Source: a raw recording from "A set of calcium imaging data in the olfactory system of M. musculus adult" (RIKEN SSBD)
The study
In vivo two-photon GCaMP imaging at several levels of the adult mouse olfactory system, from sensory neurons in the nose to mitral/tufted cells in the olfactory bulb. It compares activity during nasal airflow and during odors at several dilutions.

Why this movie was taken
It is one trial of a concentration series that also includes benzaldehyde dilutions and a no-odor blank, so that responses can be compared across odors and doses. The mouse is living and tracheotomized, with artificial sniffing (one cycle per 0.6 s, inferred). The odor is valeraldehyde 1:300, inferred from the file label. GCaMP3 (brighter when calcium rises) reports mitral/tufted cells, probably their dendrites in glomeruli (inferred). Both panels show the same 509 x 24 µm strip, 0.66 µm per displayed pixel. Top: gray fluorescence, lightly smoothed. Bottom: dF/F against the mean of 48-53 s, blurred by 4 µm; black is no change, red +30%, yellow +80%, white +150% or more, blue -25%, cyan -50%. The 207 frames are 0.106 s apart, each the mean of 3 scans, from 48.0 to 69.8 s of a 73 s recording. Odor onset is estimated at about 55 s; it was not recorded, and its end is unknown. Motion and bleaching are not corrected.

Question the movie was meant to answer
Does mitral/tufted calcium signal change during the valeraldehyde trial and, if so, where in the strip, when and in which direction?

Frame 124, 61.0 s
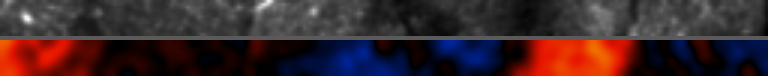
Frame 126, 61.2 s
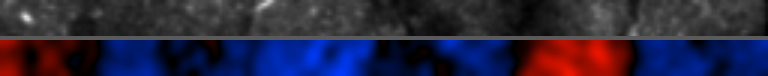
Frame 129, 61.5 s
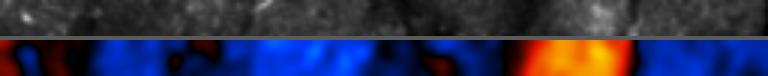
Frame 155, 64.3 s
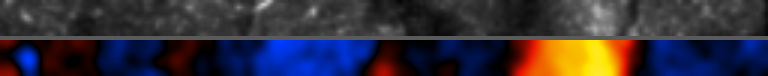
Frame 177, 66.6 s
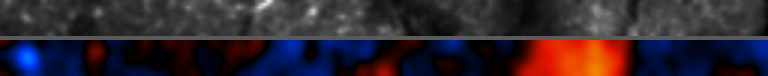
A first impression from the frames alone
Adjacent patches split into opposite states at about 61 s, one re-excited and the others suppressed. Seen: within about half a second the central, granular and beyond-gap tufts fall from excited to below rest. The tufts before the gap instead dip to about +22% and rebound to +63%, then peak near +76-87% up to 63.8 s. The boundary at the gap stays sharp. Inference: lingering odor on a sensitive receptor type, release from lateral inhibition, relief from a saturating dose or a true offset response could each cause this. The near-simultaneous switch suggests odor end about 6 s after the estimated onset, but the end was not recorded.

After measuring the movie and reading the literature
One glomerulus re-brightens as its neighbours go dark
In one trial, at the time a strong odor apparently ended, most odor-processing patches in this mouse went quiet while one that had been fading brightened again with every artificial sniff for at least eight seconds, perhaps because leftover odor drove it better than the full dose.

This rests on one trial: 1 of 5 movies, and 1 of the 5 patches that the odor excited there. No odor sensor, sniff trace, receptor-axon imaging or repeat exists, so the event is shown and its cause is inferred.

The strip contains sharply bordered patches, probably glomeruli. During valeraldehyde 1:300 five brighten and then fade. At about 61 s four go down together, three of them below rest (central +18 to -24%) and the left one to near rest. The patch before the gap dips to +22% and climbs to +85%. Every pixel there brightens and none in the other four does. The event survives frame registration (82 to 153% raw, 81 to 151% corrected) and matches the onset map (0.89). Blur, averaging or colour scaling could not invert one patch alone. Depth drift cannot be tested.

The re-excited patch pulses with the sniff at four to six times its baseline ripple, while central and granular patches lose most of the ripple that clean airflow gives them. "Suppressed" thus partly means that airflow no longer drives them. The pulsing patch led central by 64 ms at rest and lags it by 148 ms late in the trial. It was already out of step during odor, so this is not created by the switch, and in benzaldehyde 1:100 the shift depends on which neighbour is the reference.

All four odor movies change near 61 s, so odor or valve end is well supported. The blank shows no split. After benzaldehyde 1:900 and 1:8100 the same patch falls to rest although neighbours also stop in 1:900, so release from inhibition alone is not sufficient. After 1:100 it persists but at a lower level than during odor. There, the patch beyond the gap collapses during odor and slowly returns, while at 1:900 it stays excited until odor end, as expected if a too-strong dose silences and a thinning remainder revives.

I favour lingering odor with relief of a sensitive glomerulus from an excessive dose, at about 0.5. Against it, the fade was partial, the pre-gap patch barely faded in benzaldehyde 1:100, and the very sensitive granular patch stayed silent there. A true offset response, or inhibition release as a contributor, remain open.

The kind of event is known. PMC11633753 reports fading of the most sensitive glomerulus at strong doses and a rebound after odor, with fading already in receptor axons and a depolarizing-block model for both. Offset responses are in PMC3578271 and PMC4219419. Only the sniff-resolved detail in one trial is left as possibly new. The likely source paper could not be opened.

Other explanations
1. True offset response without lingering odor, such as after-firing or receptor-neuron recovery from block (about 0.22). For: offset rebounds are published, and one is explained by receptor-neuron recovery. Against: lasts over 8 s and persistence seems dose-dependent. Sniff-locking does not exclude it, because clean airflow alone also drives these patches.

2. Release from lateral inhibition as neighbours stop (about 0.18). For: neighbours cross rest at about 61.0 s, just before the rise at 61.3 s. Against: in benzaldehyde 1:900 neighbours also stop and the patch falls, so release alone is not sufficient. It may contribute.

3. Changed response to clean airflow (about 0.06). For: baseline ripple exists. Against: 4-6 times larger and retimed; in the blank the lag to central stays -42 to -54 ms.

4. Focus, motion, bleaching or display (about 0.04). Against: survives registration, opposite signs across the gap, matches the onset map. Small depth drift is untested. A one-cycle bump at about 61.3-61.45 s in several movies may be a valve pressure pulse, but it is brief.

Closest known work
PMC11633753 (opened): nearest. Same: at strong doses the most sensitive glomerulus fades, then rebounds after odor ends, in mitral/tufted cells; fading is also in receptor axons and survives GABA-B/D2 blockers; a receptor-neuron model reproduces fading and rebound by depolarizing block. Differs: ethyl tiglate, no artificial sniffing; fading reaches below rest; passages read do not describe sniff timing or opposite changes in neighbours.

PMC3578271 (opened): offset responses in 2% of 91 responding glomerular regions; 4 of 7 odor-inhibited cells rebound. Our patch was excited by the odor, not inhibited.

PMC4219419 (opened): occasional mitral off responses; none in almost 1000 tufted-odor pairs.

PMC8059884 (opened): glutamate drive can outlast odor; calcium suppression nearly always accompanied by glutamate suppression.

PMC11908152 (opened): in nearly half of glomeruli a higher dose gives a smaller response, attributed to inhibition and said not to be rapid adaptation. Offset not found in passages read.

PMC6397952 (opened): mitral/tufted cells that signal concentration decreases.

PMC4585128 (opened): habituation attributed to receptor neurons.

PMC8474650 (opened): no passage matched. Odor afterimage work (Patterson, Carleton): recalled lead, not found.

Left as new: the sniff-resolved form, out of step with neighbours that lost their airflow rhythm, in one trial.

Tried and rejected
- Lateral motion: rejected by registration. Saturation and texture change: rejected.
- Absolute sniff phase across epochs: rejected as a measure; the pump trace is missing. Only lags to other patches are used.
- A general retiming after strong odors: withdrawn. Robust in valeraldehyde 1:300 against central and granular, reference-dependent in benzaldehyde 1:100.
- Neighbour silence as a sufficient cause: rejected by benzaldehyde 1:900.
- Split in the blank: not there.
- First reader's test with other odor durations: not possible; all odor trials seem to last about 6 s.

